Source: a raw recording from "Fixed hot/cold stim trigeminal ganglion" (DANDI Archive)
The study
The authors use two-photon microscopy to image neurons of larval zebrafish while flowing water is warmed and cooled in a fixed sequence, and ask how they respond to hot and cold. Targets are the trigeminal ganglion, which holds the somatosensory neurons of the head, and, per the archive, the lateral hypothalamus.

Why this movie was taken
It is one of many recordings, with several planes per fish, each with its own run, made to sample responses across cells; it was not chosen for what it shows. Fish 47, 6 days old, nac -/-; Elavl3-H2B:GCaMP6s: neuronal nuclei brighten as calcium rises. 'vglut' in the file name may mean an unlisted second label. One plane (index 0) aimed at the trigeminal ganglion; neighbouring brain and ganglia may be in view, and nothing is labelled. Single panel, 0-1073 s, 198 frames, 5.4 s averaged each, so brief events are blurred; 0.434 µm per pixel, fixed contrast. No motion or bleaching correction: sideways or depth shifts can mimic activity. Water (°C): 24.8 at 0 s, 19.6 at 80 s, about 25 at 106-141 s, 31.0 at 176 s, 29.6 at 197 s, 34.0 at 227 s, about 32 until 323 s, 20.0 at 416 s, 18.6 at 500 s, 24.5 at 552 s, 25.7 at 635 s, about 31 at 667-742 s, 24.6 at 880 s, 19.3 at 978 s, 28.1 at 1033 s, 26.6 at 1058 s, 29.4 at 1073 s.

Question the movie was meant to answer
Does fluorescence of nuclei in this plane change with water temperature, and if so, which nuclei and at which phases of warming or cooling?

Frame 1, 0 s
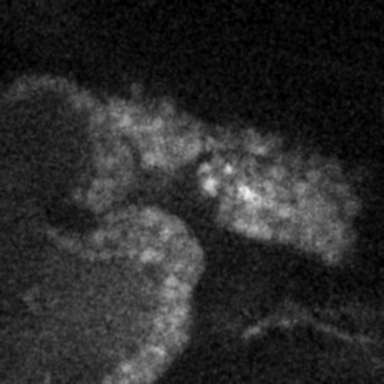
Trigeminal sensory neurons are the head's thermometers: their peripheral endings branch in the skin, where TRP channels and other thermosensitive conductances turn warming or cooling into depolarization, and their central axons carry the resulting spikes to the hindbrain. Spiking lets calcium in, some of it reaches the nucleus, and the histone-tethered GCaMP6s there reports it slowly and smoothly, so sustained firing should show better than brief bursts. The compact cluster of packed nuclei lying outside the brain is probably the trigeminal ganglion, perhaps with neighbouring cranial ganglion cells. The curved bands of nuclei beside it look like the brain's cell body layer bordering dim neuropil, which holds axons and dendrites but few nuclei. The faint arc farther away is unidentified, possibly the wall of the ear.

The coming warm and cold swings test which of these cells follow heat, cold, or the rate of change. At 24.8 °C, before the first cooling, most ganglion nuclei are dim to moderate, while a few at the end nearest the brain and toward the cluster's middle are much brighter. Those cells may be tonically active at this temperature, or simply express more indicator or be densely stacked in depth; one frame cannot separate these, so it serves as the baseline.

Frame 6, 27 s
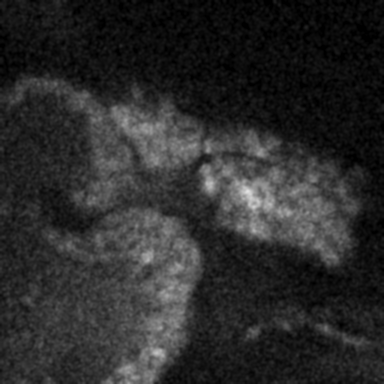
The ganglion gives no clear thermal response yet. Most of its nuclei hold roughly their starting brightness, and the bright group in its middle persists, so if those cells are tonically active, their drive has not visibly fallen. The exact temperature at 27 s is not given, but cooling toward the 80 s minimum has probably only begun.

The main change is at the end nearest the brain, where one small bright nucleus fades into its neighbours by about 5 s and the pair beside it dims more modestly. Those neurons may have been firing when recording began, perhaps in response to scan onset, with nuclear calcium then falling. A slight change in depth is at least as likely: over the same seconds a dark cleft opens between the ganglion and the thin strip of cells along its outer side, and the distant arc breaks up. The cleft suggests the strip is a separate cell group, possibly a neighbouring cranial ganglion.

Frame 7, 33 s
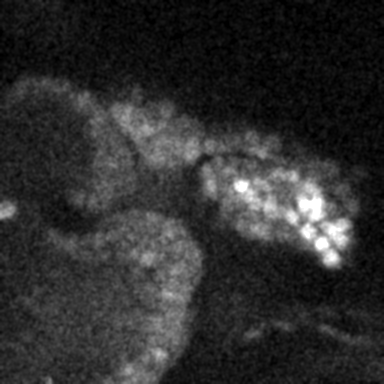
A subset of the ganglion's neurons has switched on together. Between consecutive frames, roughly ten nuclei clustered at the end farthest from the brain go from dim to among the brightest in the field, as does one nucleus in the previously bright middle group. So large a rise in nuclear GCaMP6s within about 5 s implies strong, near-synchronous firing. The cleft, the brain margin and the neighbouring strip stay in place without brightening, so a depth shift cannot easily explain it.

The water is probably cooling from 24.8 °C toward 19.6 °C at 80 s, making these cells candidate cold-sensing afferents, perhaps driven by the falling temperature itself. A change in flow or an attempted movement could instead excite touch-sensitive neurons; whether the response recurs with later cooling would help separate these. Most other ganglion nuclei do not join, so recruitment is selective. A bright spot also appears by the brain's inner tissue, perhaps a central neuron engaged at the same time.

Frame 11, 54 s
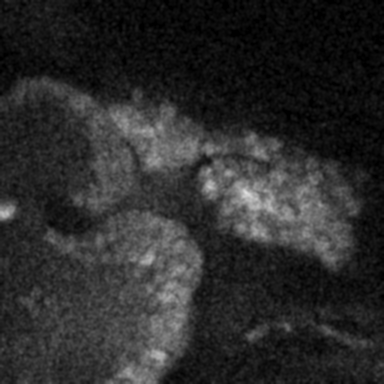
The far-end ganglion neurons have fired as a transient. They brighten further and reach their peak at about 38 s, drop sharply by 44 s, and have nearly rejoined their neighbours by 49 to 54 s. Nuclear GCaMP6s lags spiking and clears slowly, so the shared burst probably ended near the peak. The single middle-group nucleus was already fading at 38 s, so its firing stopped sooner.

With the water still cooling, to about 22 °C by 54 s, these cells are not simply reporting how cold it is. They could be rapidly adapting cold afferents driven by the onset or rate of cooling, or touch-sensitive neurons excited by a brief flow change or movement. The brain margin and neighbouring strip keep their brightness and sharpness throughout, so a change of depth cannot easily explain such a selective rise and loss.

The spot by the inner brain stays bright while the ganglion falls silent, so it need not be engaged with these cells. Its persistence while the water keeps cooling makes it a candidate cold-driven central neuron, although it sits at the edge of the field.

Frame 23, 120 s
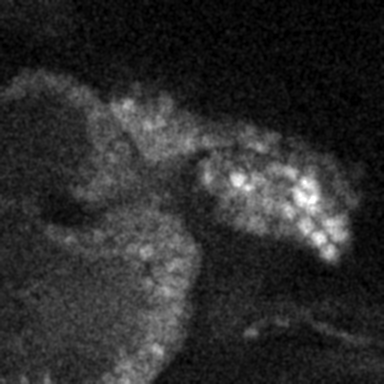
The far-end ganglion neurons fire together again, but this burst does not match cooling. They stay quiet from 54 to 109 s, through the 19.6 °C minimum at 80 s and the rewarming. Between 114 and 120 s, with the water holding near 25 °C, roughly ten or more nuclei at that end become very bright, with one strong and one weaker nucleus in the middle group. Many nuclei between them stay dim, so recruitment is again selective.

This weakens my cold-afferent suggestion: sustained cold did not drive these cells, and cooling is not obviously needed. They may be touch-sensitive neurons excited by flow changes or a movement, or thermosensors following a delayed or small temperature change. In restrained larvae, trigeminal neurons answered touch to the head but none answered water jets (PMC10423815), which makes flow alone the weaker option unless these are lateral line cells. The tissue drifts slightly from about 109 s, but drift cannot easily explain such strong brightening confined to particular cells.

The spot by the inner brain behaves differently. It was bright from 33 s, starts to fade near the cold minimum and is almost gone by 87 to 92 s as the water rewarms, and it does not return with this burst. That timing fits a neuron driven by cooling, although slight drift at the field edge may hasten its loss.

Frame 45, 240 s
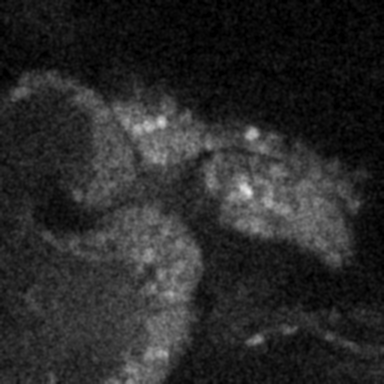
The far-end ganglion neurons fire repeatedly as the water warms. They are quiet by 142 s, then the whole tip chain and ring become intensely bright at 153 s, midway through the rise from 25.2 to 30.7 °C. They are nearly dim by 158 s and fire again at 174 s as the water reaches 31 °C. A further burst at 202 to 207 s comes as it climbs from 29.6 toward 33.6 °C, and a weaker, partial one at 223 s near the 34 °C peak. Warmth suits this series better than cooling, but the first burst came during cooling and the second near a steady 25 °C. Warmth may therefore act indirectly, perhaps by making the fish move and so exciting touch-sensitive neurons.

Different cells probably follow heat itself. In the group beside the brain one nucleus climbs gradually from about 150 s. It, roughly two neighbours and one nucleus in the outer strip stand out by 202 s and remain bright at 240 s, while the far end is silent. Their persistence suggests sustained drive by warm water. A middle-group ganglion nucleus starts rising at about 165 s, is intensely bright from 190 to 202 s and again at 223 s, then falls back by 240 s in water still above 33 °C. Because it rises before the far-end burst, it is probably a separate warming-activated neuron that adapts.

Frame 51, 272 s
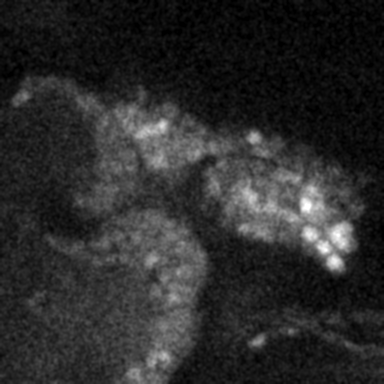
The far-end ganglion neurons fire another strong burst, this time while the water holds near 32 °C, so their bursts do not require a changing temperature. They are dim at 267 s, and by 272 s about six or more nuclei are among the brightest in the field, which implies near-synchronous spiking. Faint rises in the same nuclei at 245 and 256 s, each lasting a single sample, are probably weaker bursts.

The tissue moves by only a fraction of a micrometre with the strong burst, and the brain margin and outer rim keep their brightness and sharpness. A change of depth would not brighten only this group. The small displacement does suit a movement of the fish, so these cells could be touch-sensitive neurons excited by its own attempts to swim, although intermittent firing driven by warmth remains possible.

The outer-strip nucleus and the three beside the brain stay bright throughout without joining, consistent with sustained warm drive. The middle-group nucleus settles to a lower level despite steady warmth, which suits a cell that answers warming and then adapts.

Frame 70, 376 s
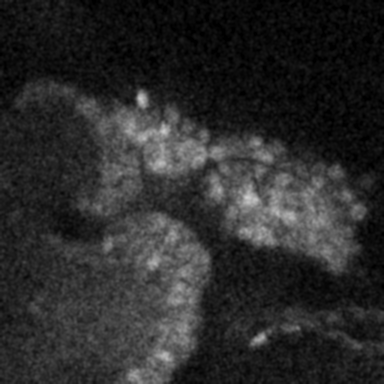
The far-end ganglion neurons fall nearly silent within about 6 to 12 s of their burst. Only faint, partial rises follow, at 300 s in steady 32 °C water and at 370 s during the cooling that begins after 323 s. No full burst accompanies this largest cooling so far, which argues against falling temperature as their trigger and leaves touch or movement, possibly promoted by warmth.

The suspected warm-driven cells are losing their drive. The outer-strip nucleus stays prominent until about 343 s, then dims toward its neighbours by 376 s. In the group beside the brain, some nuclei fade while the water is still warm, and the last prominent one softens during cooling, so only part of that group tracks heat closely.

One nucleus on that group's outer edge does the opposite: it is faint until about 330 s and clearly bright by 359 to 376 s, making it a candidate cooling-activated neuron. The plane is also drifting, since more marginal nuclei become distinct, so depth may contribute to these changes. The ganglion's middle nucleus brightens briefly at 332 to 338 s, just as cooling starts, so warming is not its only drive; after that it varies little.

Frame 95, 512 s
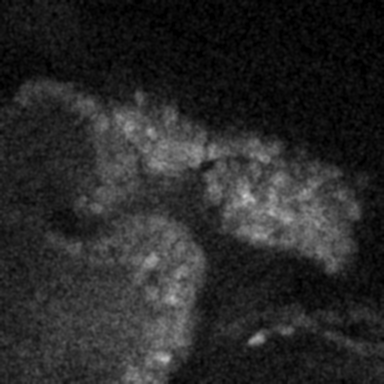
A sparse set of neurons fires during the steep cooling and falls quiet while the water stays cold. By 398 s two nuclei on the ganglion's far outer edge, one in the outer strip next to the brain-side group, and one within that group have brightened. The group's nucleus and one far-edge nucleus are brightest at 419 s, just after the water reaches 20.0 °C. All fade from 447 s and nearly match their neighbours by 490 to 512 s, though the water is colder still, 18.6 °C at 500 s.

Cooling averages about 0.13 °C per second until 416 s, then almost stops, so these cells probably signal falling temperature, or adapt quickly to cold. The candidate on the brain-side group's outer edge also fades from 447 s, which fits. Drift may deepen the late fading, but neighbouring nuclei stay visible.

The larger far-end population never fires as a group, further separating its bursts from cooling. The ganglion's middle nucleus dims only slightly, so it is probably not cold-driven.

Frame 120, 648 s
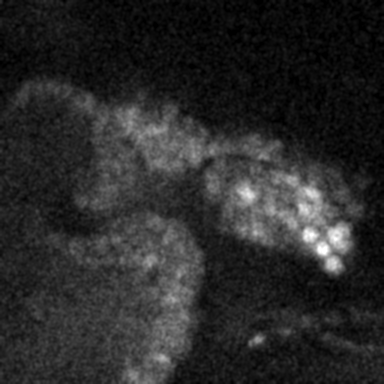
The far-end ganglion ensemble fires twice more, and both bursts come as warmth returns. It is dim until 550 s, bright at 556 s just as the water reaches 24.6 °C after the cold period, fading at 561 s, and dim from 566 to 643 s. It lights up again at 648 s, when the water has climbed from 25.7 to about 28 °C. Both times the chain of nuclei at the tip and a ring slightly closer to the brain stand out. The middle nucleus joins more clearly at 648 s.

These two events fit rising temperature, but earlier ones in steady warmth do not. The long silence in cold water suggests that warmth makes the bursts more likely without setting their exact time. Touch-sensitive neurons excited by the fish's own movements, which would be commoner when warm, remain a consistent though unproven explanation.

A change of depth is a poor one. In both events the brain margin, outer strip and outer rim keep their brightness to within a few percent and stay about as sharp. The tissue slid by about a micrometre near 534 s, and that did not light these cells. The suspected heat-driven cells beside the brain are still muted, the clearest of them risen only slightly from its level in the cold.

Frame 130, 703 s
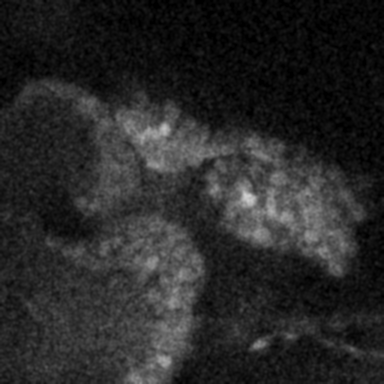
The suspected heat-driven neurons beside the brain re-engage as the water warms to about 31 °C. At least two nuclei there, muted at 648 s, stand out by 659 s, are prominent by 692 s and are still bright at 703 s. Recurrence in a second warm period strengthens the case for sustained warm drive, although their identity with the earlier cells is probable, not certain. The outer-strip nucleus does not clearly return.

The ganglion's far-end ensemble behaves differently: it is dim at 654 to 670 s, bright again at 675 s in steady 31 °C water, and nearly dim by 681 s. The loss is quick for nuclear GCaMP6s, which suggests a short burst early in the sample. The tissue moves by about half a micrometre at 675 s, but the brain margin keeps its brightness and sharpness, so brief firing, perhaps with a movement, is more likely than cells drifting into focus.

The middle nucleus brightens with this warming too. It is strongest from 664 to 686 s, just after the steep rise to 31 °C, then softens while the water stays warm. It did much the same during the first warming, which supports a warming-activated, adapting neuron.

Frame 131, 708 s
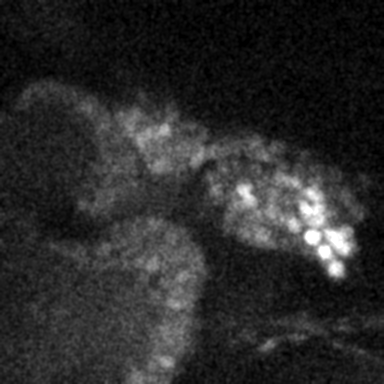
The ganglion's far-end ensemble fires again in a single step, with the water still near 31 °C, so no temperature change explains its timing. About ten nuclei, from the tip through the ring nearer the brain, go from dim to among the brightest in the field, and a neighbour of the bright middle nucleus brightens with them. Other ganglion nuclei change little.

The tissue shifts sideways by about half a micrometre at the same moment, yet the outer rim and brain margin keep their brightness and stay about as sharp as before. Faint nuclei also occupy nearly the same places beforehand. Both points favour neurons firing where they are over already bright cells coming into focus. The coincident displacement suggests a movement of the fish, so touch-sensitive neurons responding to that movement are the likeliest explanation, but the recording carries no measure of behaviour.

The suspected heat-driven nuclei beside the brain remain visible without joining, consistent with continued warm drive.

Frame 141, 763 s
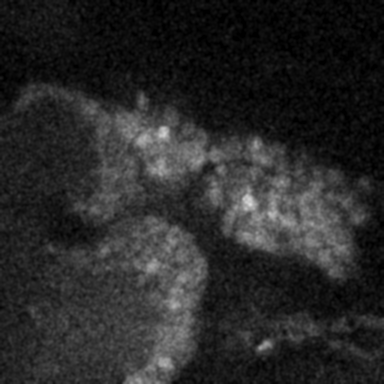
The far-end ensemble keeps firing in short bursts while the water stays warm. It is dim by 714 s, bright to a moderate degree at 730 s, dim again from 735 to 746 s, strongly bright at 752 s and dim by 763 s. The same tip chain and ring stand out each time. The first of these comes in steady water near 31.5 °C and the second as slow cooling begins, so neither needs a thermal trigger of its own. The tissue moves by less than half a micrometre with each, and the brain margin and outer rim do not change with them. Repeated synchronous firing, perhaps with small movements of the fish, therefore remains likelier than repeated exposure of steadily bright cells.

The middle group behaves differently: a lower neighbour becomes its brightest nucleus at 724 to 730 s, then fades by 746 s. It rises before the 730 s burst and outlasts it, which looks like a brief individual response.

The suspected heat-driven nuclei beside the brain persist, one sharply bright at 763 s. With the water still above 30 °C, this fits sustained warm drive; the cooling toward 24.6 °C will test it.

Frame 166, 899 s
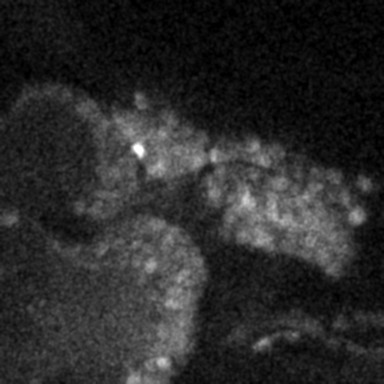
Falling temperature again recruits a sparse set of neurons, while the suspected heat-driven cells lose their drive. As the water cools from about 31 °C toward 24.6 °C at 880 s, the bright heat candidate beside the brain holds through 784 s, softens by 806 s and sinks toward its neighbours by 855 s, as expected if warmth sustained it.

Cells seen in the earlier cooling brighten again: the nucleus on the brain-side group's outer edge by 784 to 806 s, and two far-edge ganglion nuclei by 806 to 817 s, when cooling is steepest. All sag by 850 to 860 s as cooling slows, and one far-edge nucleus climbs again by 899 s as it steepens, so they seem to follow the rate of fall. An outer-strip nucleus brightens by 806 to 828 s and weakens later, but it lies where the strip's warm-driven nucleus was, so its identity is uncertain.

By 822 to 828 s, one nucleus on the brain-side group's brain-facing edge goes within about 10 s from inconspicuous to strikingly bright, and it stays so through 899 s. It did not respond to the earlier cooling, so its link to temperature is unproven.

The far-end ensemble fires a moderate burst at 861 s in water near 25 °C and fades over about 10 s. Nothing else in the tissue changes with it, which is what firing in place predicts.

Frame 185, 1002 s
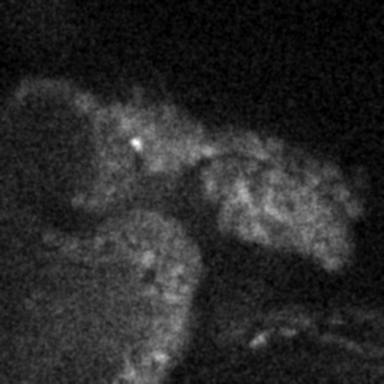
Renewed cooling from 24.6 to 20.1 °C recruits sparse neurons again, while the nucleus on the brain-side group's brain-facing edge stays bright. The far-edge ganglion nucleus and one in the outer strip brighten by 904 to 915 s and are strongest at 931 to 948 s; a second far-edge nucleus joins by 925 to 931 s. The same cells had weakened when cooling slowed before 880 s, so their return as it steepens supports sensitivity to the rate of fall.

Cooling nearly stops after 931 s, with a minimum of 19.3 °C at 978 s. The far-edge nuclei sag over this period but the stronger one is still bright at 980 s, so a sustained response to cold adds to the response to cooling. One nucleus in the brain-side group even peaks late, at about 970 to 980 s. Another nucleus there is very bright only from 910 to 920 s and fades by 936 s, a brief burst.

Between 980 and 1002 s the water rewarms to about 24 °C, and the far-edge, outer-strip and late brain-side signals are nearly lost, as expected if warming removes cold drive. The tissue also slides by a micrometre or two at this time, so the drop is not perfectly clean, but several widely separated cold-active nuclei fall together. The brain-facing nucleus dims only modestly.

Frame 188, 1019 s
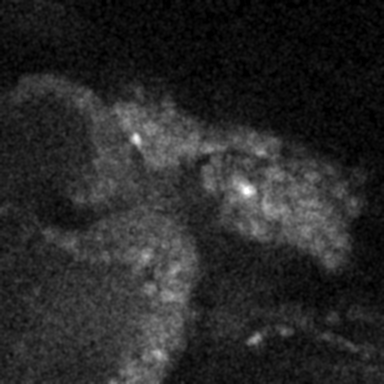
The ganglion's far-end neurons fire once more, after more than two minutes of quiet in the cold. The tip chain and ring go from dim at 1002 s to near the top of the range at 1008 s, as the water rewarms steeply through about 26 °C, then drop back among their neighbours by 1013 s. Such a quick loss from nuclear GCaMP6s suggests a short burst early in the sample. The tissue moves by less than a micrometre during the burst, and comparable slides at 996 and 1002 s lit none of these cells, so a change of depth alone is unlikely. The return of firing with warmth fits their earlier pattern, and movement exciting touch-sensitive neurons remains a plausible route.

One nucleus in the middle group then brightens sharply at 1019 s, while the far end is dim. The water has just risen from 19.3 to 27.8 °C, and a nucleus at this place also brightened during both earlier warmings, so it is probably a warming-activated neuron.

The persistently bright nucleus beside the brain remains so, somewhat dimmer, so warming has not silenced it. The heat candidates there have barely begun to re-engage.

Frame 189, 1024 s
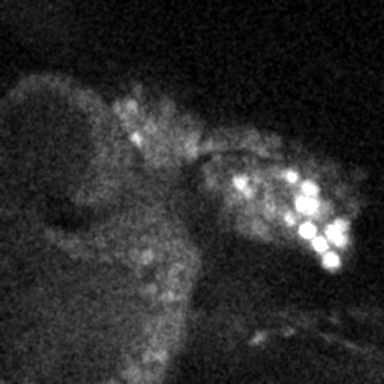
The far-end ganglion neurons fire again in one step, only about 16 s after their last burst and with a dim gap between. About ten nuclei in the tip chain and ring reach or near the top of the display range, making this one of the strongest bursts of the recording. The outer rim and the brain's marginal nuclei keep their brightness to within about 1%, so the ensemble has most likely fired where it lies. The water has just warmed to nearly 28 °C and may have promoted it, directly or by making the fish move, but similar bursts came in steady warmth.

Recruitment reaches beyond the far end. In the middle group the nucleus that brightened at 1019 s stays bright, while its neighbour, which has joined several earlier bursts, lights up and becomes the brighter of the two. The first therefore remains a warming candidate and the second behaves as part of the ensemble.

A nucleus at the outer end of the group beside the brain also brightens. The same place rose more weakly with earlier bursts, including 153, 174 and 1008 s, so it is probably a central or neighbouring ganglion cell active at the same moments. The persistently bright nucleus nearby dims a little but remains visible.

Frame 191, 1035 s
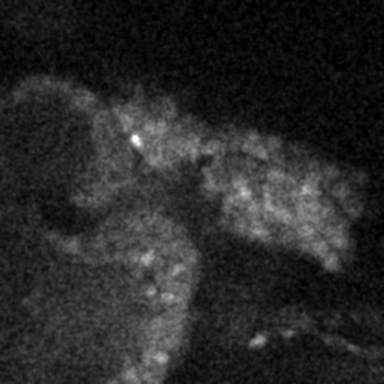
The nucleus on the brain-facing edge of the group beside the brain is still strongly bright at 1035 s, although the water has warmed from 19.3 °C to about 28 °C. It dimmed by roughly a third between the cold minimum and 1024 s and is now regaining brightness. Persistence through this warming argues against a simple cold response: its calcium may clear slowly, its drive may not be thermal, or slight focus changes may account for the dip. The nucleus at that group's outer end fades as the far-end burst ends, so it goes with that burst and is not a warm candidate.

The ganglion's far-end neurons fall silent in two steps. At 1029 s several ring and middle-group nuclei have dimmed while the tip stays bright, and by 1035 s all are close to their neighbours. A change of depth would be expected to alter the surrounding nuclei as well, and these look much the same, so the uneven first step more likely means that some cells stopped firing sooner than others. That makes this burst longer than most, probably lasting beyond one sample.

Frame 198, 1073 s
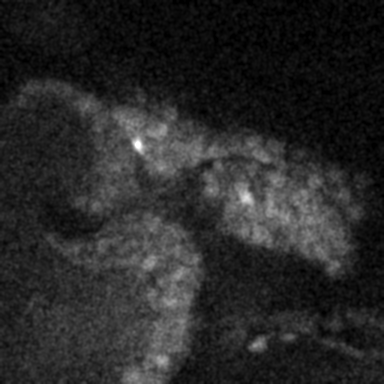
The ganglion stays mostly quiet as the recording ends: its far-end ensemble does not fire again, even though the water dips from 28.1 to 26.6 °C and then warms to 29.4 °C. Warming alone, or a small fall from warmth, is therefore not enough to bring those cells up, which fits an intermittent trigger such as movement.

One middle-group nucleus, modest at 1046 s, is slightly brighter by 1057 s and strongest at 1068 to 1073 s, as the water warms again. Its rise starts during the small dip, so a simple heat response is unproven, although it also brightened during earlier warmings.

The nucleus on the brain-facing edge of the group beside the brain remains intensely bright throughout. About 95 s after the cold minimum, slow calcium clearance is no longer a good explanation, so my tonic-cold reading should be dropped: it may be firing for non-thermal reasons, be calcium-loaded, or have drifted into focus.

The clearest of the earlier heat candidates beside the brain recovers only partly. It nearly doubles its cold-period brightness as the water reaches 28 °C and holds that level to the end, well below its earlier peak in 31 to 34 °C water. This is what graded warm drive would give.

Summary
Trigeminal sensory neurons turn skin temperature and touch into spikes, and nuclear GCaMP6s reports the resulting calcium slowly. Most nuclei in the probable ganglion and neighbouring brain changed little here, and thermal candidates were sparse. One nucleus in a cell group beside the brain followed water temperature closely (correlation about 0.87): it rose from about 150 s, stayed bright to about 343 s, fell with cooling, returned at about 659 to 784 s and recovered partly after 1030 s. One or two neighbours did so less clearly. A middle ganglion nucleus brightened mainly during warming (about 165 to 223, 648 to 686 and 1019 s) and then adapted. Nuclei on the ganglion's far edge and beside the brain brightened during cooling at 359 to 430 s and more weakly at 784 to 828 s. The far-edge cells and an outer-strip nucleus rose again at 904 to 980 s. They sagged when cooling slowed and were lost on rewarming, as if they mainly report falling temperature.

Far-end ganglion neurons fired together around 33 to 44, 120, 153, 174, 202, 272, 556, 648, 675, 708, 730, 752, 861, 1008 and 1024 to 1029 s, with weaker or partial bursts near 223, 245, 256, 300 and 370 s. Surrounding tissue kept its brightness and sharpness during these bursts, one of them (861 s) came with almost no displacement, and in two other planes of this fish the far-end cells are also dim except in similar brief bursts. Real synchronous firing is therefore likelier than a change of depth. The tissue often moved by a fraction of a micrometre at the same time, so the trigger may be the fish's own movement.

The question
Partly. A few nuclei probably change with temperature. Beside the brain, one to three follow sustained warmth (240, 692 to 703 and 763 s) and lose signal on cooling (806 to 855 s). Far-edge ganglion nuclei follow cooling (398 to 430 and 915 to 948 s) and weaken when it slows or reverses. Repetition supports both classes, but cell identity across periods is probable rather than certain. One place in the outer strip brightened both in the first warm period and in the last cooling, so it may hold two cells. The first, briefer cooling to 19.6 °C did not drive the far-edge cells; only a spot by the inner brain, at the field edge, was bright from 33 to 81 s, with faint returns in the later coolings. The far-end bursts have no fixed thermal phase, but 19 of 20, weak ones included, came with the water at 24.5 °C or above, a range that fills about 64% of the recording. Uncorrected motion and the absence of anatomical labels prevent a reliable count of responsive trigeminal cells.

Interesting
1. Far-end bursts concentrate in warm or rewarming water: no full burst was seen between about 283 and 556 s or between 866 and 1002 s, which include the coldest periods. Across this and two other planes of the fish, 48 of 51 bursts came above 24.5 °C, against about 65% of the time. The exceptions were two during a first cooling and one early in a rewarming. Warmth may make the fish move more and so excite touch-sensitive neurons; in other work trigeminal neurons answered head touch but not water jets, and the anterior lateral line ganglion lies close by (PMC10423815). The association is fairly secure, the route is a guess. Tail tracking, paralysis and ganglion-specific labels would test it.

2. One nucleus on the brain-facing edge of the group beside the brain turned on within about 10 s near 822 s and was still intense at 1073 s, after rewarming. It could be persistent activity, calcium loading in a damaged cell, or drift into focus. The persistence is clear, the cause is not. Longer depth-corrected recording with a viability dye would help.

3. The cell that tracks warmth most closely lies beside the brain, outside the probable ganglion, whereas in the ganglion one middle nucleus answers warming and far-edge cells answer cooling. This may reflect separate sensory populations or central relay neurons. Confidence is low from one plane; trigeminal-specific labelling and repeated ramps across planes would test it.

